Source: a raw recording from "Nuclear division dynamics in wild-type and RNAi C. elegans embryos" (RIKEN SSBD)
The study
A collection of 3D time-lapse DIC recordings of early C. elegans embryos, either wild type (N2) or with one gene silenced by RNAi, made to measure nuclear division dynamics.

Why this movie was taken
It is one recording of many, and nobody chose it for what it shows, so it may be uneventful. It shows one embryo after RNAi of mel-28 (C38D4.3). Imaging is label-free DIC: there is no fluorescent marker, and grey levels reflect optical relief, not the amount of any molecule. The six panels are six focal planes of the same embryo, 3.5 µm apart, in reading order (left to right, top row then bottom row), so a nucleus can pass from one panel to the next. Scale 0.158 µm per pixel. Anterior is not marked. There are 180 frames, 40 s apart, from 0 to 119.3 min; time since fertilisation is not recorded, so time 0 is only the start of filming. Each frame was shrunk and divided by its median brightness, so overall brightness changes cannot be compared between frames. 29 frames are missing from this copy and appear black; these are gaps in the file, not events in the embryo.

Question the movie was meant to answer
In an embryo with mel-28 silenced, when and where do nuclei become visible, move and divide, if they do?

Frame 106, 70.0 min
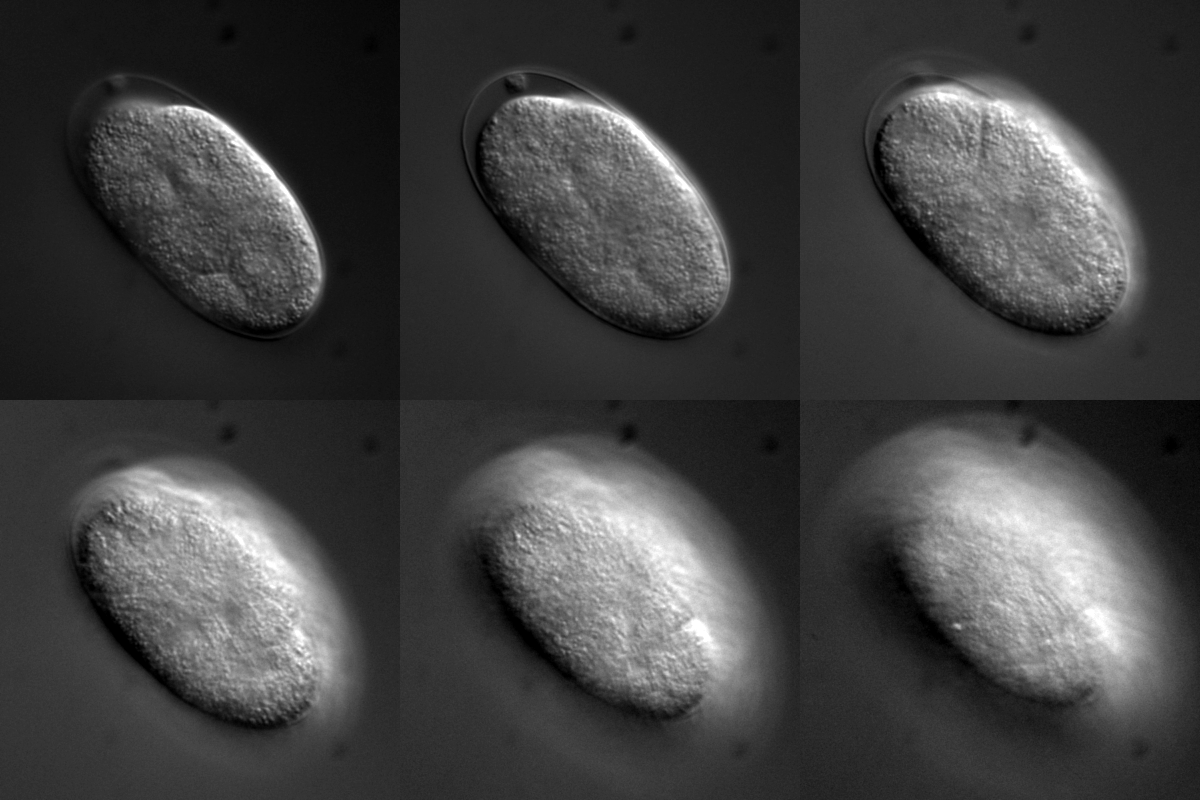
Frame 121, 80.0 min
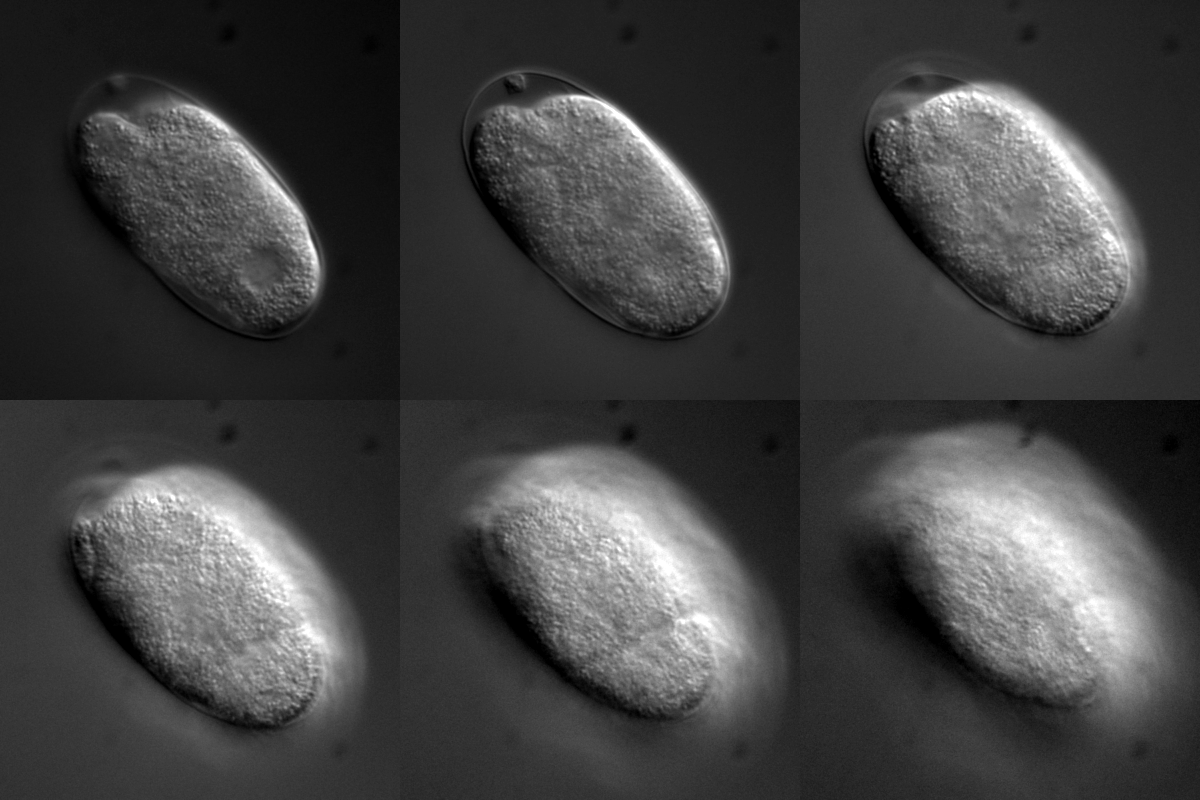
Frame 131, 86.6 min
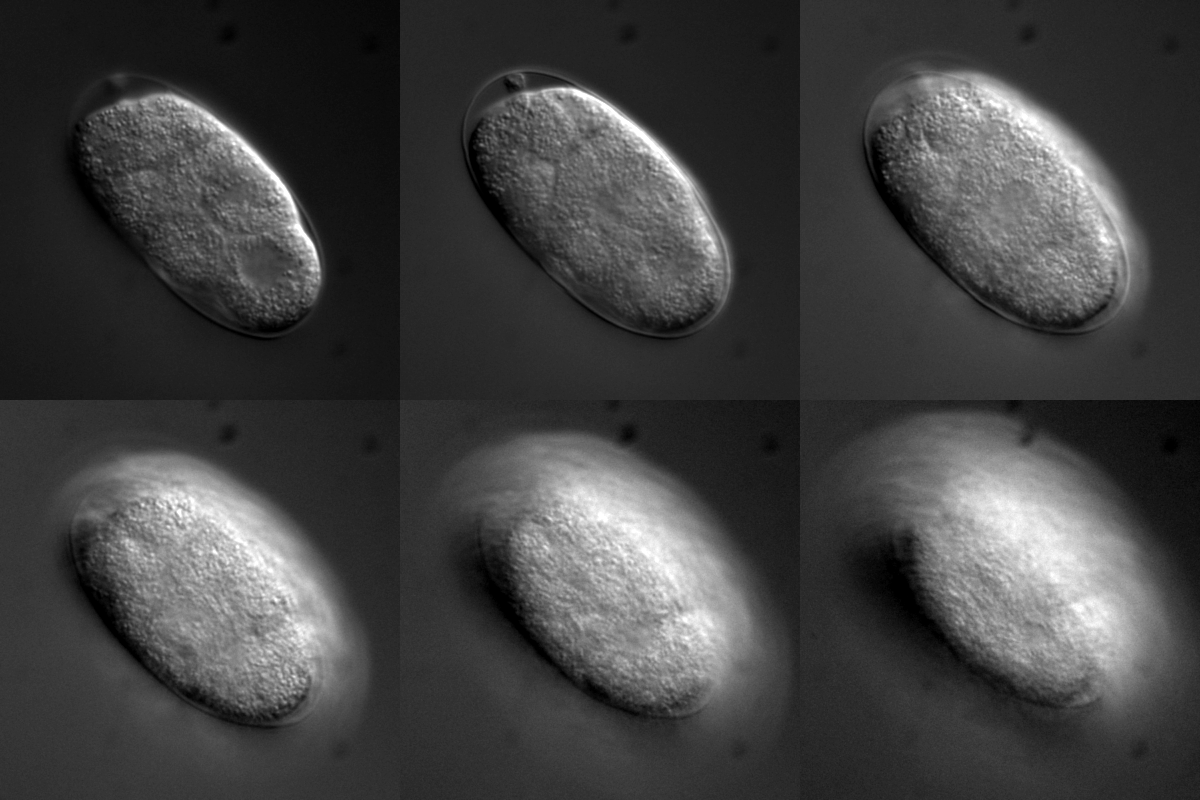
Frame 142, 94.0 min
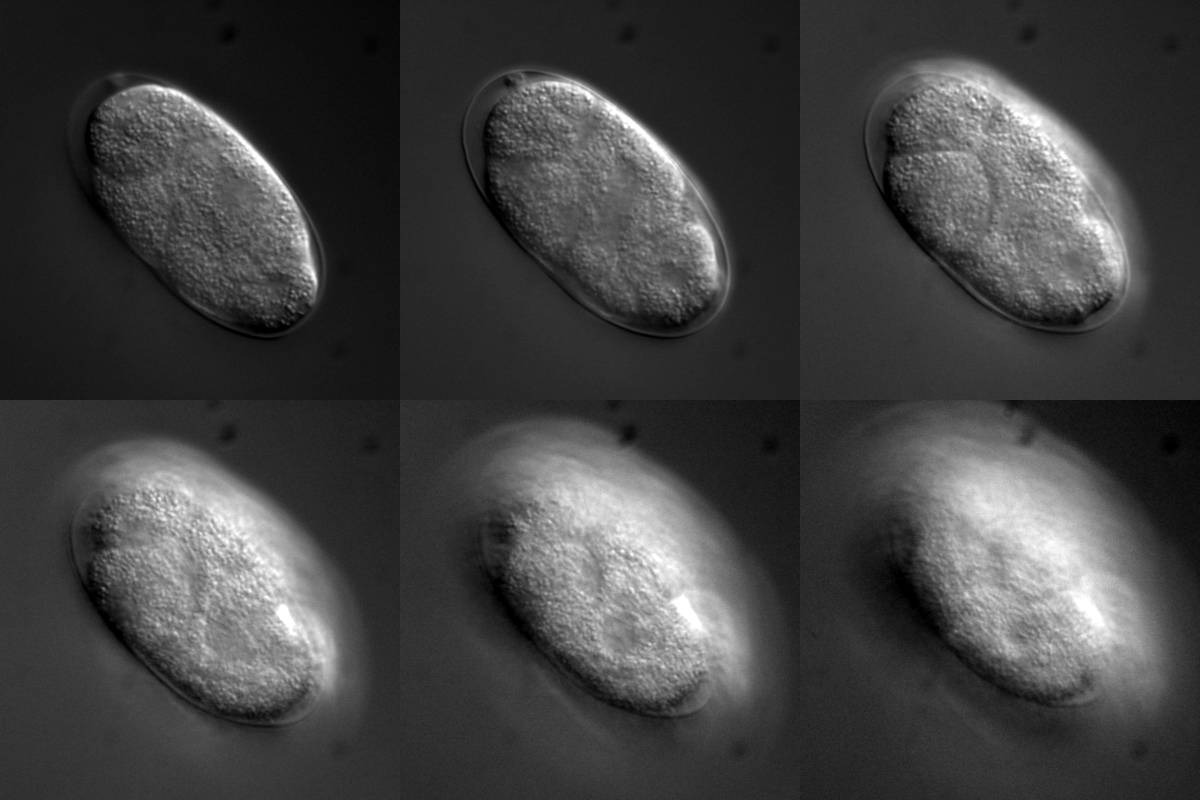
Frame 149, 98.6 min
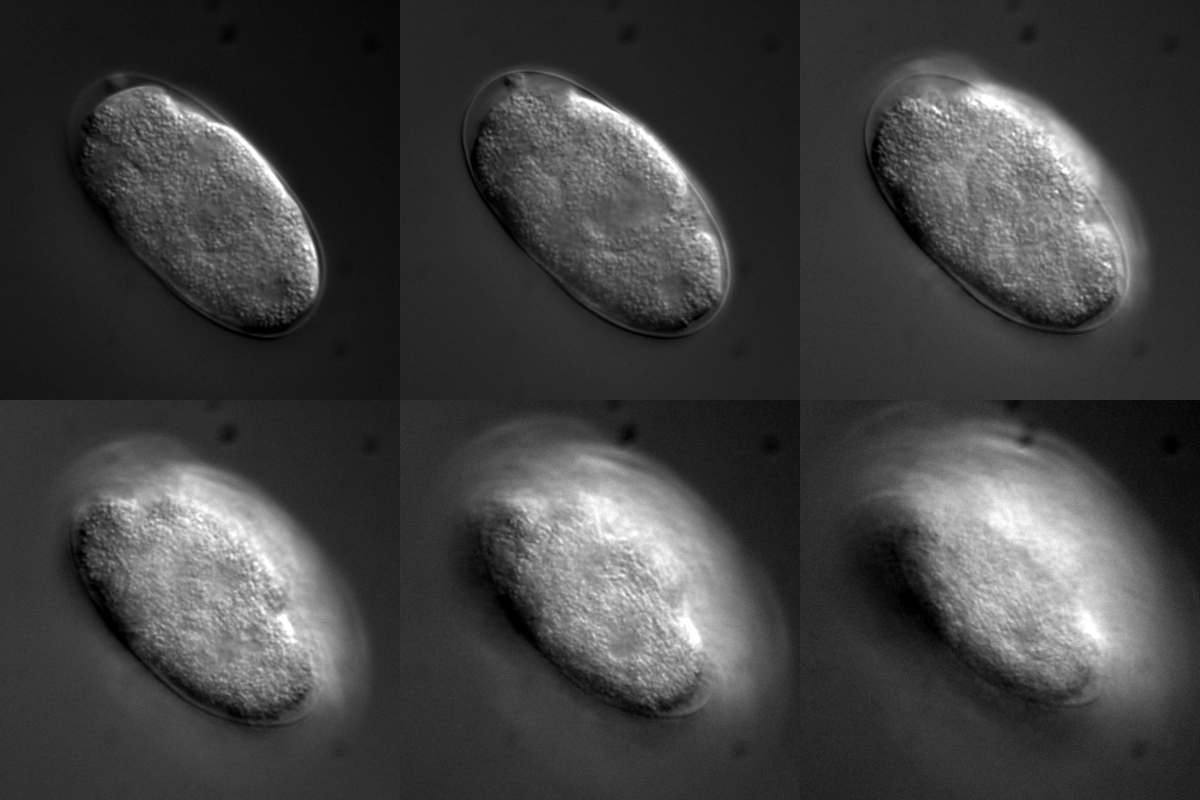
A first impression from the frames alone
The posterior germline-side cell grows, loses and regains a nucleus in an embryo otherwise almost without visible nuclei. Seen: a clearing widens from about 3 µm near 71 min to about 7 µm with a crisp edge at 86.6 min. Only diffuse patches remain in every plane at about 92-94 min, and a new clearing appears near the tip from about 99 min. Known: nuclei lacking MEL-28/ELYS gain few pores and swell poorly. Inference: this slow cell can still import enough to build a nucleus and then pass through mitotic breakdown. The long interphase may allow this, or residual MEL-28 may be unequally inherited. This would make interphase length, and not only pore supply, a limit on nuclear rebuilding.

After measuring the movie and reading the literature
A nucleus builds, vanishes and returns at tail end
In one worm embryo depleted of a nuclear-pore assembly protein, a cell at the posterior end slowly grew a clear nucleus-like area, lost it at what looks like division, and then showed a new one, but a sister embryo makes such nuclei in more cells and the movies do not show that a long interphase is the cause.

What cannot be tested comes first. The proposed cause, that a long interphase lets one cell rebuild a nucleus despite losing MEL-28/ELYS, needs altered cycle length, secure lineage and MEL-28 levels per cell. These label-free movies offer none of the three; my lineage check was ambiguous.

The visible sequence is real, once, in one embryo. At the posterior tip a clearing appears at 71.3 min (2.6 µm), grows to 5.8 µm by 84-87 min, fades at 92-93 min and is absent from planes 1-3 at 94.7-96.7 min; a new one is present from 98.7 min and is about 4-5 µm at the end. The first is detected in 23 of 23 readable frames, f110-139. Single frames of the second overlap the tail of random sites, but neither window's persistence was matched at any of 120 fixed sites. The same detector finds wild-type P2 in 25 of 32 frames. The cell rounds before the loss, so I infer mitotic breakdown; no furrow was resolved. Deep planes hold no compact nucleus (0 of 9 frames, planes 5-6), only haze.

Processing is unlikely to create it. Median scaling is uniform within a frame and cannot make a local smooth disc, and my texture measure is relative within each plane. Missing frames (145 and 148, during the gap) coarsen timing by one frame at most, and shrinking may hide small nuclei. Focus is a real limit: deeper planes are hazy, so nuclei elsewhere may be missed.

The posterior cell is not special in general. In the one other mel-28 movie it does the same (32 of 39 frames), but P1 (22 of 35) and a neighbour, probably EMS, also form nuclei. Compact clearings number 54 here, 204 there, and 458 and 613 in two wild types. Graded depletion is the simplest reading, though unmeasured.

Timing goes against one waiting time. Here P1 lasted about 23 min yet gave only small scattered detections (6 of 26 frames), and the P2 region before 71 min gave 1 of 28. The first clearing came about 23 min after P2 formed, but the second about 5 min after the first faded, and the sister's about 7 min after P1 cleavage. If the cell is a P2 daughter or AB-derived lobe, its interphase was about 20 min, not 45.

The nearest paper I opened, PMC4920428, already reports reduced P1 nuclear growth and delayed P1 division when MEL-28 is truncated. What remains new is a single-embryo description of a later posterior cell doing this. Lineage-traced embryos with a lamin or import reporter would be needed.

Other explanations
(a) Different depletion between embryos or cells, more residual MEL-28 where nuclei appear: for, sister P1 forms nuclei in 22 of 35 frames versus 6 of 26 small scattered detections here, and 204 versus 54 clearings; against, no protein is measured. About 45% as main contributor. (b) Centrosome/aster clearing: plausible for the diffuse patches at 91-94 min and not excluded for the earliest patch at 98.7 min; against for f112-137, which is round, crisp, DIC-shadowed and growing for about 17 min. About 7% for the main clearing. (c) Vacuole: dissolves as the cell rounds up and a new one follows; about 4%. (d) Nucleus left focus: no compact object in planes 1-6 during the gap, but deep planes are hazy and a vague patch is visible; about 7%. (e) Different cell, a P2 daughter after division near 70 min (new boundary f107-110) or an AB-derived lobe: about 35% together; then interphase was about 20 min, not about 45. (f) Depth bias: plane 1 is sharp, deeper planes hazy, so nuclei elsewhere may be undercounted.

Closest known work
Nearest: PMC4920428 (opened, selected passages). Same: MEL-28 impairment reduces nuclear growth (P1 nuclei 32% smaller in volume) and delays P1 (AB-to-P1 gap 154 s control, 424 s mutant; partly ATL-1 dependent). Differs: a truncated transgene and P1, not RNAi and a later posterior cell; no interphase-length test in passages read. Left as new: only a DIC description, in 1 embryo, of late nuclear appearance in a later posterior cell through loss and reappearance. PMC3887534 (opened): summarises severe nuclear envelope defects in mel-28 embryos; the 2006 originals were not opened. PMC9296133 (abstract only): Ndc1 promotes pore assembly and nuclear growth. PMC1175842 (opened): nuclear boundary blurs at division onset in DIC.

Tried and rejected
Blob listing without shape limits picked up rims and smooth cytoplasm; replaced by a path-guided measure. Its >20 µm2 null did not test the smaller second clearing, so a persistence null was run. The P1 and P2 periods were first judged by eye and then measured with the same detector. Planes 5-6 were added for the loss interval. Lineage identity could not be settled from every available frame f97-112, planes 1-3. The second nucleus's sister cell could not be followed in hazy planes. Ten searches found no report of interphase-length-limited nuclear rebuilding after mel-28 loss (32 among them); weak evidence of absence.

